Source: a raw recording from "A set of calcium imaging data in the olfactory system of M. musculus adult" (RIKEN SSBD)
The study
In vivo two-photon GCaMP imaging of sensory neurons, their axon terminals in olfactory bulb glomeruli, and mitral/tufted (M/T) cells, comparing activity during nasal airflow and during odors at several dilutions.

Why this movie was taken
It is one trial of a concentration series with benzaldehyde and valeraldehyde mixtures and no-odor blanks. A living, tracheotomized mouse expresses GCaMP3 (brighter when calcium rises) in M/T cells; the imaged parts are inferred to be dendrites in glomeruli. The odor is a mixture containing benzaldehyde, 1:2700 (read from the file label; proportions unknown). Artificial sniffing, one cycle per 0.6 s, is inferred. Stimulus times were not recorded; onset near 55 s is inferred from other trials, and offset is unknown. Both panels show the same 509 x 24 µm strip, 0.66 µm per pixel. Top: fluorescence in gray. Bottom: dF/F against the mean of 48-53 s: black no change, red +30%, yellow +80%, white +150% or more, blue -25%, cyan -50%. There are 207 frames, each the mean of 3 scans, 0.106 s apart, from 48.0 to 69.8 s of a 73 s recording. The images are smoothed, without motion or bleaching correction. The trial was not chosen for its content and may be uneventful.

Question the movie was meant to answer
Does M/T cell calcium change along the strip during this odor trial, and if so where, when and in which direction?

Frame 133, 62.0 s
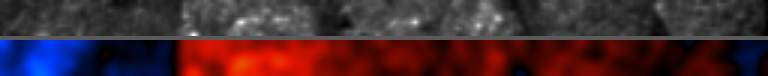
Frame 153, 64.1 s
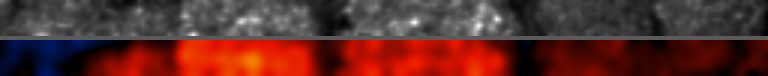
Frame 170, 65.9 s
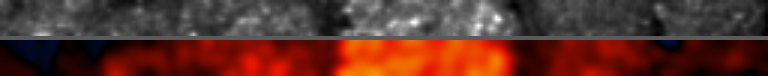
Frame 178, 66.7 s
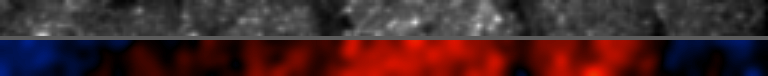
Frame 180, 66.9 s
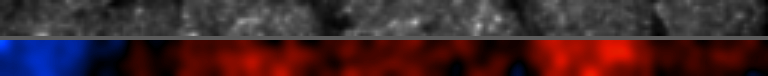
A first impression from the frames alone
M/T tufts undershoot, then re-excite in a near-even staircase, one step per sniff. Frames and notes: after pulsing between about 15 and 40% during the inferred odor, mid-strip falls to about -12% at 62.7 s. Successive sniff peaks are then about 2% (62.9 s), 18, 33, 46 and 55% (65.3 s). The next peaks are about 50 and 32%, and by 67.2 s peaks are only 16-21%. Gains of about 9-16% per sniff, a delayed maximum about 3 s after the break, and a fall faster than the build-up do not look like a single rebound burst. Established: odors can inhibit or antagonize receptors, and glomerular inhibition can outlast its drive. Inference: as the mixture clears, an antagonizing or inhibiting component may leave first, so the activating component drives these tufts again until it clears too. Slow decay of glomerular inhibition would also give a staircase. The undershoot suggests drive and inhibition lapse at different speeds. Notes report related behavior in other trials, so it may be repeatable.

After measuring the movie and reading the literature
Smell-responsive glomerulus falls silent, then climbs back
After an odor apparently ended, one patch of the mouse olfactory bulb dropped below its resting calcium level, missed one sniff, then grew brighter over five sniffs before fading; a similar but smaller sequence appeared in one weaker trial and no such sequence in the single no-odor trial.

What cannot be tested comes first: there is no valve or odor trace, no single component, no sensory-axon signal and no same-dose repeat. All five movies come from one mouse, and odor offset near 62 s is inferred from a steep fall of a neighbor.

The observation is real. In the mid-strip glomerulus, mitral/tufted dendrites pulse to about 40% per sniff late in the odor, fall to -11.6% at 62.7 s, then peak at 2, 18, 33, 45 and 54% before fading. Troughs rise in parallel. Six sub-regions agree. One pulse is missing only in this glomerulus among those that keep pulsing, so the nose was still ventilated.

Each frame averages three scans and covers about a sixth of a sniff, so averaging cannot create a change over five sniffs, though it limits phase precision. Spatial smoothing is far smaller than the glomerulus. It is one plane, so no projection is involved. The excerpt stops at 69.8 s and hides the tail. Uncorrected motion was negligible here. The color scale understates size.

It repeats in form, within limits. Excitation, undershoot and climb occur in 2 of 4 odor movies, both benzaldehyde mixtures, the weaker one short. The valeraldehyde mixtures are silenced during odor, then climb to 102% (1:300) or 16% (1:100). A fixed detector finds the climb in 3 of 4 odor movies and 0 of 1 blank. Against specificity, it also finds slow climbs in a left-hand glomerulus, in two odor movies and in the blank, at 13-25% against 44% here.

Half-rise is later at the stronger dose in 2 of 2 pairs, and offset differences are too small to explain it. Size, however, follows dose in opposite directions in the two pairs.

In 2 of 2 benzaldehyde movies the glomerulus peaks 135-161 ms earlier in the sniff during odor than before, and only 10-56 ms earlier during the climb. This, and the failure of G3 and G6 to re-rise, argues against replay by a second pulse, but lower concentration and adaptation could do the same. In 0 of 2 valeraldehyde movies does the phase return during the climb.

The best reading is a delayed OFF response: suppression outlasts odor and lapses over sniffs. The antagonist-first idea is possible and untested.

The nearest paper opened, PMC13066794, already reports post-odor inversion in mouse M/T glomeruli. What remains is the three-part sequence with its sniff phase after a mixture. The source's Figure 6/S6, not seen, may plot it. I score a new case of a known kind.

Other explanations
1. Second odor pulse, residual plug or shared late stimulus change: about 0.15. For: G1 climbs and dips with G4 in Bz2700, G5 peaks about 66.8 s. Against: G3 and G6, driven to 100 and 106% by the same mixture, do not re-rise, though they may be adapted; G4's phase differs from its in-odor phase in 2 of 2 Bz movies, though a lower concentration would also delay it; 0 of 1 blank. Needed test: valve and photoionization trace; cannot be run.

2. Lateral inhibition, then release: about 0.25, a subset of the best class. For: G3 stays up to about 65 s. Against: correlation only, and G4's dip begins as G3 falls.

3. Single intrinsic rebound burst: under 0.05. The maximum comes about 3.3 s after the fall begins, over five sniffs.

4. Antagonist component clears first (first reader's idea): about 0.2, a subset of the best class. Mixture proportions and single odors unknown; adaptation fits as well.

5. Indicator summation as sole cause: under 0.05, although at tau 0.6 s the last step vanishes.

6. Motion, bleaching, altered airflow, slow baseline drift: about 0.05. G4 gains 44% against 5-10% changes in the blank, but one blank is a thin control.

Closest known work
Nearest: PMC13066794 (opened). Two-photon imaging of mouse M/T dendrites in glomeruli; ON and OFF responses anticorrelated, suppression after offset of active glomeruli, rebound after in-odor suppression, lasting seconds; release of inhibition suggested. Same: structure imaged, post-odor inversion, time scale. Differs: awake mice, single odors at fixed concentration (authors say mixtures and concentration scaling are untested). Left as new: excitation, undershoot and multi-sniff re-excitation within one glomerulus after a mixture, with its sniff phase (2 Bz movies, one mouse). The Val pattern (silenced, then rebound) is already of their kind.

PMC3578271 (opened): OFF responses and rebound firing in juxtaglomerular neurons; interneurons, not a multi-sniff climb.

PMC11908152 (opened): nearly half of M/T glomeruli rise then fall with concentration, benzaldehyde included; in-odor responses only.

PMC8059884 (opened): facilitating and suppressive glutamate input over inhalations, little evidence for postsynaptic suppression; leaves an input origin open.

PMC6397952 (opened): M/T cells sensitive to concentration decrements within a sniff.

PMC7335155 (opened): widespread antagonism in sensory neurons; plausibility only.

PMC6597857 (opened): inhalation timing; no post-odor climb in the passages read.

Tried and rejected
- Airflow pause at 62.3 s: rejected, neighbors pulse.
- Indicator summation as sole cause: rejected at tau 0.3-0.45 s; at 0.6 s five steps shrink to four.
- Motion, duplicates, saturation: rejected.
- Later odor offset as the cause of later climbs: rejected, 0.1-0.2 s against 0.85-1.06 s.
- Climb detector as specific to G4 or to odor: not supported; it hits G1 in two odor movies and G1 in the blank, and misses Bz8100 G4.
- Phase return as a rule: 2 of 4 odor movies, and partial. G2, the phase reference, is weak during odor (amplitude 1.9%, SD 40 ms in Bz2700), so I rechecked on a fixed clock.
- Single-hump dose curve on washout: fits Val300, but not excitation, undershoot, excitation in Bz2700.

